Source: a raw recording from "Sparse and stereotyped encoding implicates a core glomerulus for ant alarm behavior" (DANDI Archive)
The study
The authors image odour-evoked calcium responses in the antennal lobe, the brain's first smell centre, of living clonal raider ants (Ooceraea biroi). They ask how alarm pheromones are represented across glomeruli and how alike this is between individuals. Ants were given alarm pheromones, general odorants or paraffin oil (negative control).

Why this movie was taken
It is one of many recordings, from the unilateral alarm pheromone set, not chosen for what it shows. A worker aged 92-99 days expresses GCaMP6s in olfactory sensory neurons (ObirOrco-QF2, 15xQUAS-GCaMP6s, ie1-DsRed); their axons end in the glomeruli and brighten as calcium rises. 4-methyl-3-hexanol (48%) is given from 2.3 to 7.3 s. Right antennal lobe, two-photon; up is lateral, right anterior, though the picture may be rotated or mirrored. Left panel: fluorescence. Right panel: rise over the first two volumes, black 0% or less, white +150%; falls are not shown. 40 volumes, about 1.2 s apart, 0 to 47.18 s; 0.385 µm per pixel. Each panel projects 8 of 33 planes (35-140 µm deep), so depth is lost. Sideways shifts were corrected; bleaching and depth drift were not, and movement can cause speckle, patches or bright edges on the right.

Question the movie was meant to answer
Does calcium in the antennal lobe change around the odour pulse, and if so where, when and for how long?

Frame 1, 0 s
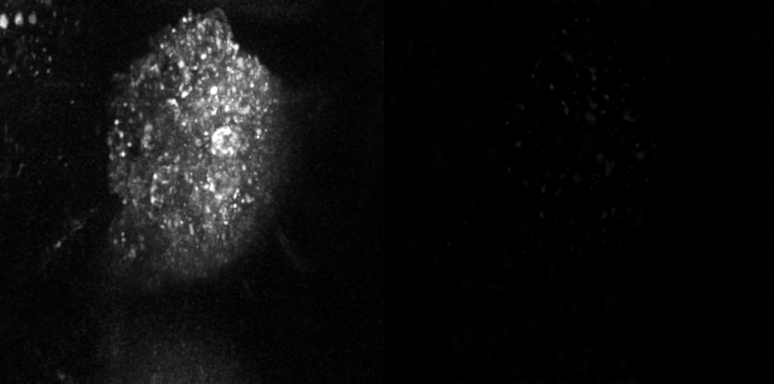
The antennal lobe is at rest, about two seconds before the alarm pheromone arrives. Sensory neurons in the antenna detect odours through receptors paired with the co-receptor Orco, and their axons end in glomeruli, where they contact projection neurons and local interneurons. Only the Orco-expressing sensory neurons carry GCaMP6s, so the lobe is seen through its input axons; the cells downstream are dark. When an odour opens receptor channels, spikes reach the terminals, calcium enters and GCaMP6s brightens. In other insects, neurons sharing a receptor generally converge on the same glomerulus, so an odour's identity is carried by which glomeruli light up. The experiment asks which ones 4-methyl-3-hexanol recruits, and for how long.

Labelled axons and terminals fill the lobe as dense bright grains. One rounded glomerulus stands out with a bright, clumped rim and darker core, and a fainter one lies beside it; in honeybees, for example, sensory terminals crowd the glomerular rim in this way. Its resting brightness could mean spontaneous firing, dense axons or strong indicator expression, and one frame cannot separate these. The change map is almost black, with only scattered specks, as expected because this volume is part of its own baseline.

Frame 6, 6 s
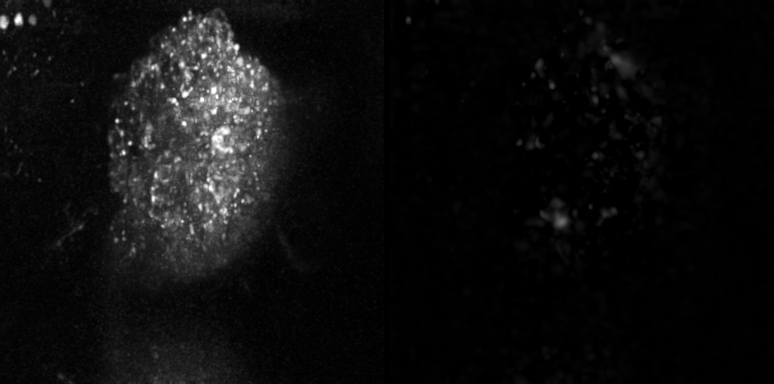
The sensory axons give no secure response yet, although 4-methyl-3-hexanol has nominally been on for almost four seconds. The clearest candidate is a compact patch in the posterior, medial part of the lobe, if the stated orientation holds. Diffuse rises there at 2 to 4 s give way to one spot that stands 50 to 60% above baseline at 5 s and holds at 6 s. Calcium entering the terminals of one glomerulus could do this. But the peak shifts place as it forms, the fluorescence there only regains its 0 s level, and another recording of this ant with the same odour lacks the early rise, so tissue movement is about as likely.

A weak streak at the anterior-lateral margin, present from about 2 s, becomes a rounded patch at 6 s, while a posterior-lateral string of puncta starts to brighten. The marginal patch comes at the same time in the other recording, so the first calcium entry is more likely there than a chance shift of the lobe's edge.

The resting-bright glomerulus has opened from ring to C by about 1 s, before the odour, so the tissue was already changing depth. A late start could lie in odour delivery: in related ant experiments, redirecting air through the odour vial took 3 s (PMC11265976), and whether the nominal times allow for this is unknown.

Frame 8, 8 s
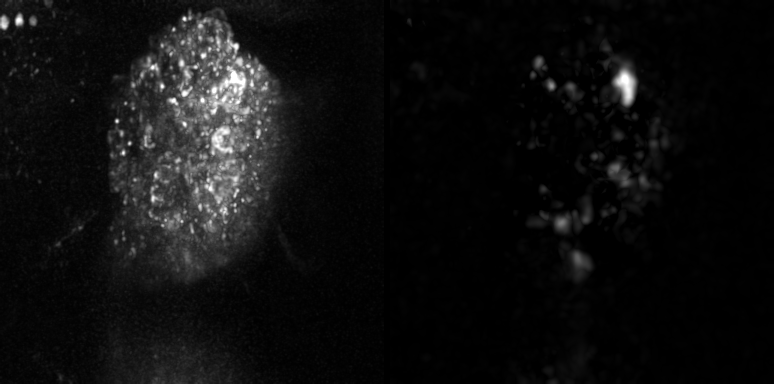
Sensory axons of one anterior-lateral glomerulus, or a tight pair, now respond strongly: their calcium signal jumps from about 8% above baseline at 6 s to about 95% at 7 s, and part of the core reaches the +150% end of the map at 8 s. The same spot brightens in the fluorescence while the resting-bright glomerulus keeps its open C, so local calcium entry explains this better than movement. The response centres medial to the diffuse patch at 6 s, which may have been a shallower part of the same input.

Other inputs join at nearly the same time. The posterior-lateral puncta jump to 35 to 60% at 7 s, a second site appears at the lobe's medial edge at 7 s and strengthens by 8 s, and a central rise develops by 8 s. The posterior-medial patch, by contrast, changes little. Another recording of this ant shows the dominant, posterior-lateral, medial-edge and central sites starting at 7 to 8 s too, so one common, delayed odour arrival probably sets most of this timing, while strength differs with receptor sensitivity.

Calcium is still rising about a second after the nominal odour end. Late or lingering odour, continued firing and slow GCaMP6s kinetics could all contribute. Recruitment is broader than at 6 s but still covers a minority of the lobe.

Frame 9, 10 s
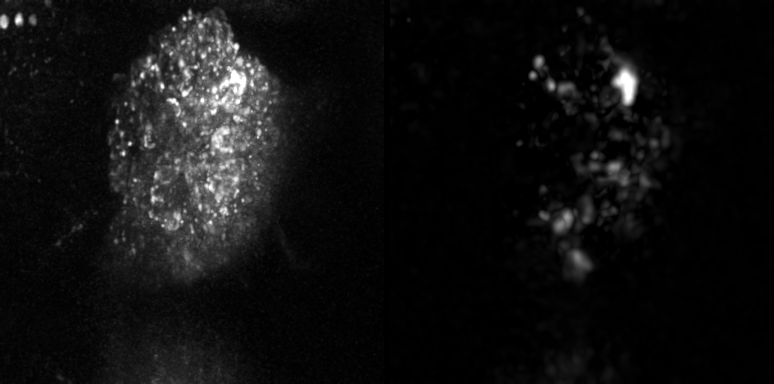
Input to the antennal lobe keeps building almost three seconds after the nominal end of the odour, so the effect of 4-methyl-3-hexanol on the sensory axons outlasts the nominal pulse. The anterior-lateral glomerulus, or pair, still dominates: its response has broadened and now sits at the map's +150% ceiling, which hides how high it climbs. Late-arriving or lingering odour, or continued receptor-driven firing, probably keeps calcium entering its terminals, since GCaMP6s decay alone would not explain growth.

The posterior-medial site strengthens and resolves into two adjoining spots, with matching terminals brighter in the fluorescence. The newer spot more than doubles within one volume. These could be two neighbouring glomeruli or clusters of terminals within one. The medial-edge site also strengthens, by about a third.

Weaker rises spread through the central lobe and strengthen in the posterior-lateral string of puncta. These are probably less sensitive inputs joining. The resting-bright glomerulus keeps its open C, so a sudden depth shift is an unlikely cause of the whole spread, though small movements may add specks. No site is clearly recovering yet.

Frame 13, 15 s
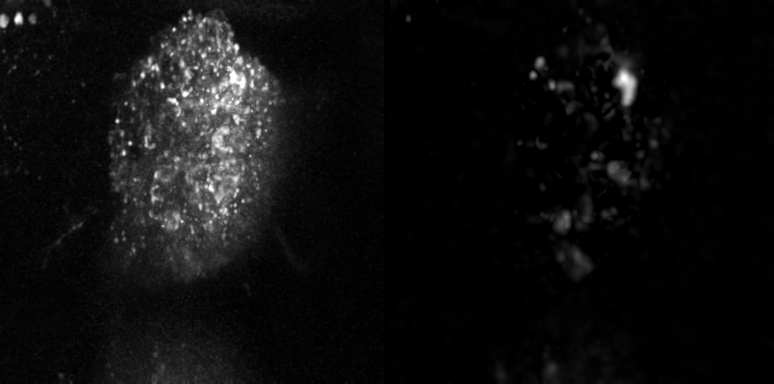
Sensory input to the antennal lobe passes its peak and starts to recover, at different rates in different places. In the dominant anterior-lateral glomerulus, or pair, the area at the map's ceiling is already about a quarter smaller at 11 s than at 10 s, and nearly gone by 15 s. Its core stays at the ceiling until 12 to 13 s, so the height of its peak is hidden, but its decline has evidently begun.

The weaker inputs fall slowly to 13 s, then many drop together by 15 s. Anterior rises lose roughly half their signal and the posterior-medial and medial-edge sites about a third, while the central haze thins to one compact, rounded site that probably marks a single glomerulus. Clearing odour would silence weakly driven axons first in this way, though a small depth shift may add to such a shared step. The inner posterior-lateral puncta also lose a third to a half, as odour responses would; the outer two lose little.

Calcium still elevated about seven seconds after the nominal odour end probably outlasts GCaMP6s decay alone, pointing to late or lingering odour or prolonged firing. The resting-bright glomerulus keeps its C but dims steadily, so bleaching or slow depth drift continues beneath the responses.

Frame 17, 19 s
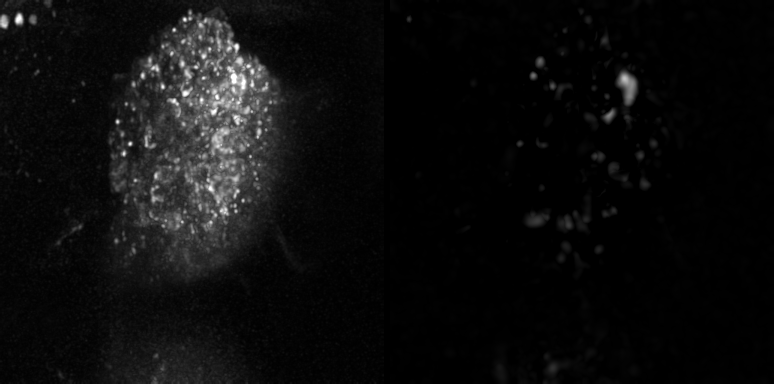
Sensory axons continue to recover, and calcium now falls visibly even in the dominant anterior-lateral glomerulus, or pair. It is below the map's ceiling by 17 s and has lost about a third of its 15 s level by 19 s, though it remains the strongest response about 12 s after the nominal odour end. Pumps and exchangers in the terminals are probably now removing calcium faster than the waning firing admits it. The weaker inputs lose proportionally more: the posterior-medial and central sites fall by about two thirds, and the medial-edge site is nearly gone by 19 s.

The posterior-lateral puncta decline as well, most by a third to more than a half, with one outer punctum slower. Their rise and fall follow the odour-driven sites, so they are probably responding terminals, though their small size leaves them open to movement.

Between 18 and 19 s many sites drop together, the haze around the dominant response disappears and the resting-bright glomerulus loses its clear C. That shared step probably includes depth drift, so it cannot all be calcium clearance. Drift may also explain a patch posterior to the posterior-medial site by 18 s, and a small streak medial to the dominant glomerulus that sharpens from 16 s; late-responding inputs are possible but less secure.

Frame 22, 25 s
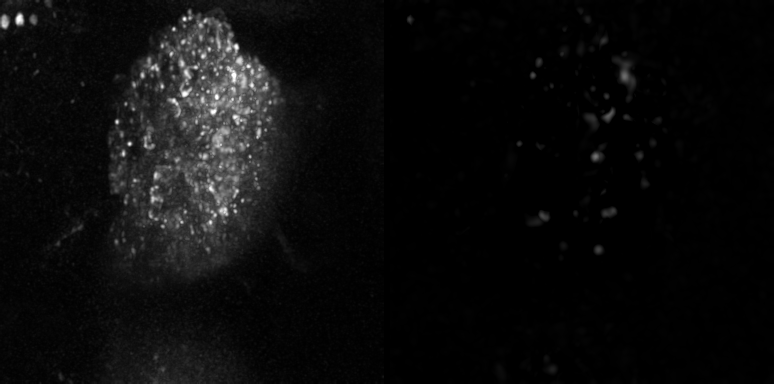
Sensory axons have now mostly recovered, about 18 s after the nominal odour end. The dominant anterior-lateral glomerulus, or pair, loses calcium gradually, from a bright, solid core at 19 s to a dim, patchy remnant at 25 s, although a diffuse fringe reappears laterally at 21 s. The posterior-medial pair, already faint at 19 s, is gone by about 23 s, and the rounded central site disappears by about 24 s. The strongest input is therefore the largest remaining response, as expected if its terminals had more calcium to clear or if its receptors still detect traces of odour. Two of the posterior-lateral puncta also linger weakly, while their inner neighbours are nearly gone.

A different set of small puncta, together with the streak medial to the dominant glomerulus, holds nearly steady or sharpens slightly. The patch posterior to the posterior-medial pair shrinks to a small crescent. Because fine grains in the fluorescence also change shape, these leftovers probably reflect terminals shifted in depth from their baseline position; slow calcium responses are less likely.

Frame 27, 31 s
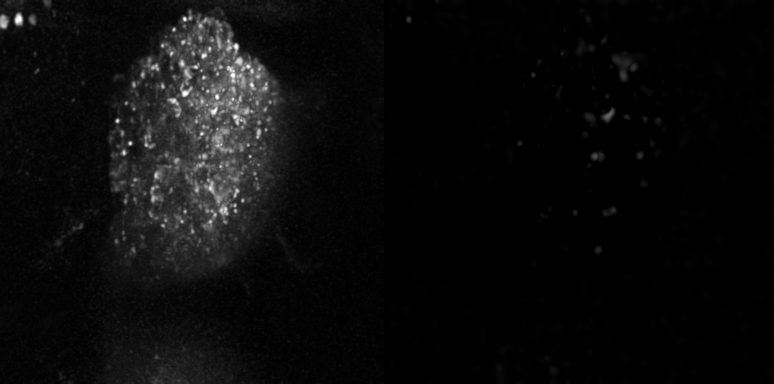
Sensory input to the antennal lobe is now close to rest, about 24 s after the nominal odour end. The dominant anterior-lateral glomerulus, or pair, keeps a compact remnant to 29 s, which gives way to a dim, diffuse patch at 30 to 31 s. Calcium there is probably still draining slowly, though a shift in depth could account for the change in shape. The posterior-medial site is reduced to scattered traces by 31 s.

The odour-driven inputs do not appear to fire again. At 28 s many puncta brighten together, even along a thin process outside the lobe, and most fade by 30 s. A central patch also comes and goes between 27 and 29 s. Such a brief, shared rise suggests tissue movement rather than renewed receptor firing.

The last posterior-lateral puncta flicker with that shared rise and have largely faded by 31 s, which fits a slow end to their response with some movement on top. The streak medial to the dominant glomerulus barely changes, which still favours displaced terminals over a lingering response.

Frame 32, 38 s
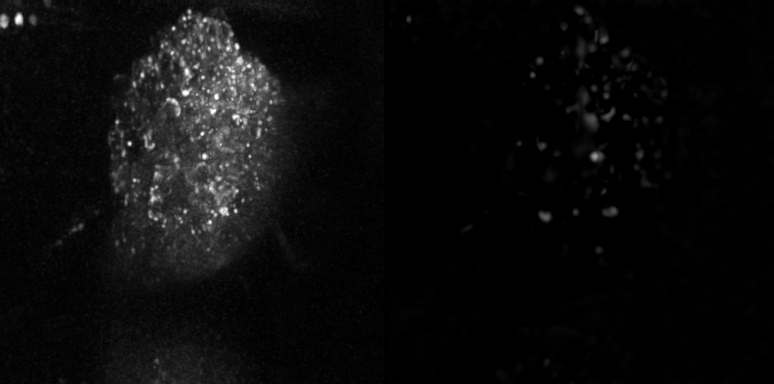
The odour-driven sensory axons show no convincing second response; instead the lobe probably settles at a slightly different depth about 26 to 28 s after the nominal odour end. From 33 to 35 s many separate puncta brighten and sharpen together, then stay nearly steady to 38 s. Over the same period the fine grain of the whole lobe departs further from its baseline pattern, a crisp arc posterior-lateral to the resting-bright glomerulus stands out, and that glomerulus itself stays dim and blurred. By 38 s the thin process outside the lobe brightens too. Receptor firing would not be expected to change so many unrelated structures in step, so displaced terminals explain this better.

The dominant anterior-lateral glomerulus, or pair, keeps its dim, diffuse patch to 34 s, then breaks into small specks by 35 s. Its calcium may be back near rest, but the shift hides when. A central patch beside the persistent streak grows by 35 s and holds. Spontaneous or late input remains possible there, though its timing favours movement, as does that of a compact spot in the posterior-medial lobe.

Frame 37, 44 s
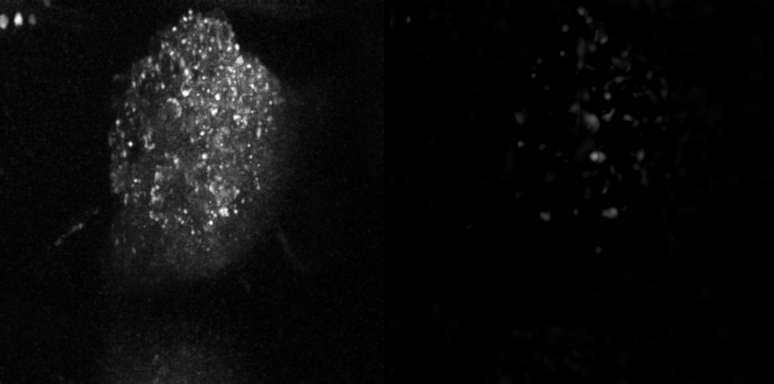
The sensory axons stay close to rest about 30 to 36 s after the nominal odour end, with no sign of a second response. The central patch, the streak beside it and many scattered puncta hold almost the same positions and brightness from 38 to 44 s, while the resting-bright glomerulus stays a faint blur and the arc posterior-lateral to it keeps its outline. A plateau this steady in so many separate places fits terminals held at a slightly different depth from their baseline. Sustained firing in one or two of them cannot be excluded, especially in the central patch.

At the dominant anterior-lateral glomerulus, or pair, the core stays near baseline and only a faint patch at its lateral margin comes and goes between volumes without a trend, so its input has probably returned near rest. The thin process outside the lobe loses its apparent rise. A small patch at the posterior margin, faint at 42 s, strengthens by 44 s; edge movement is likelier than late odour input.

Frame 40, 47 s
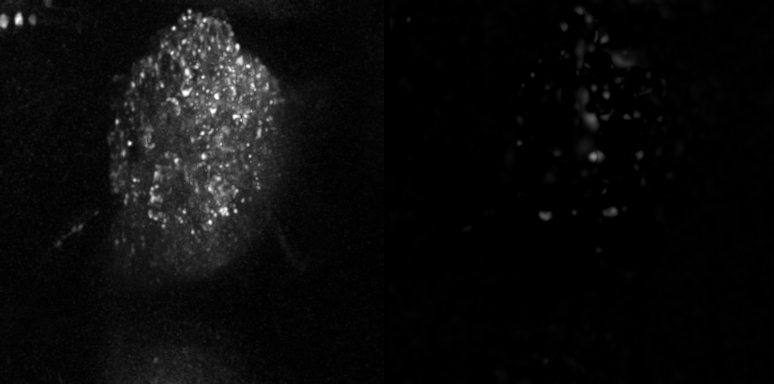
The recording ends with the sensory axons near rest, about 40 s after the nominal odour end, and with no secure second response to 4-methyl-3-hexanol. A dim, diffuse patch returns at the lateral margin of the dominant anterior-lateral glomerulus, or pair, mainly at 47 s, while its core stays near baseline, and faint haze extends along the central patch and streak. Weak spontaneous firing could do this, but the thin process outside the lobe regains its apparent rise at 46 s and the resting-bright glomerulus remains only a faint blur, so a small depth shift is likelier. The posterior-margin patch fades by 46 s, which also argues against sustained late input there. The compact medial and central spots stay nearly steady, as displaced terminals would.

Across the movie, the best-supported response is therefore a sparse set of inputs: one dominant anterior-lateral site, with weaker central, medial-edge, posterior-lateral and posterior-medial ones. Most rise between 7 and 10 s, at the end of the nominal pulse or just after it, and have mostly recovered by 25 to 31 s.

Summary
Orco-expressing sensory neurons carry odour information from the antenna into antennal-lobe glomeruli. Receptor-driven spikes admit calcium into their terminals, and GCaMP6s reports it. Before odour, the change map is nearly black. One anterior-lateral glomerulus, or tight pair, climbs steeply from 7 s, reaches the map's +150% ceiling at 8 s, fills most of it around 10 s and is shrinking by 11 s. Posterior-lateral puncta and medial-edge, central and posterior-medial sites respond more weakly, mostly from 7 to 10 s. The weak sites lose proportionally more first; the dominant input is below the ceiling by 17 s, and most responses are nearly gone by 25 to 31 s. Late or lingering odour or continued firing probably prolongs calcium entry. From 33 s, scattered puncta hold steady, probably because tissue depth has shifted.

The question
Largely answered for where, less so for how long. Calcium in sensory terminals rises around the pulse, most securely in the anterior-lateral glomerulus or pair: absent at 0 s, steep at 7 to 8 s, saturating the map at 10 s, still strong at 19 s and a dim remnant by 25 s. The fluorescence there brightens too. In a second recording of this ant with the same odour, the dominant, medial-edge, central and posterior-lateral sites rise again at 7 to 8 s, but the posterior-medial patch seen here at 5 s does not, so that early rise is insecure. Most of the lobe shows no secure rise; alarm pheromone responses in this ant are reported as sparse (PMC11265976). Peak height and end times remain hidden by map saturation, drift and bleaching. Depth projection prevents counting glomeruli, falls are invisible on the map, and no paraffin-oil control was available for comparison.

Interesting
1. Dominant terminals keep elevated calcium more than 10 s after the nominal odour end. This could mean sustained receptor firing or lingering odour at this high concentration. Late arrival would also help: most sites start together about 5 s after nominal onset, and related experiments describe a 3 s delay in redirecting air (PMC11265976). I am confident of the persistence, not of its cause. Measuring odour with a photoionisation detector, recording sensory spikes and lowering the concentration would separate these.

2. The dominant input looks selective. In this ant's recording with 4-methyl-3-heptanone, the central site responds strongly while the anterior-lateral one shows almost nothing. One known alarm-sensitive glomerulus, PGa, likewise ignores 4-methyl-3-heptanone (PMC11265976), but whether this is that glomerulus is a guess. Confidence in the difference is moderate, with one heptanone recording compared. Repeated trials of both odours, paraffin oil and a depth-resolved glomerular map would test it.

3. The resting-bright glomerulus opens from ring to C before the odour and dims steadily to under half its starting brightness. It also dims in this ant's other two recordings compared, including the heptanone one, so bleaching or depth drift is likeliest; reduced spontaneous firing or presynaptic inhibition could contribute. Confidence in the dimming is high; in inhibition, low. Depth-registered signed traces, a calcium-independent reference label and no-odour trials would test it.

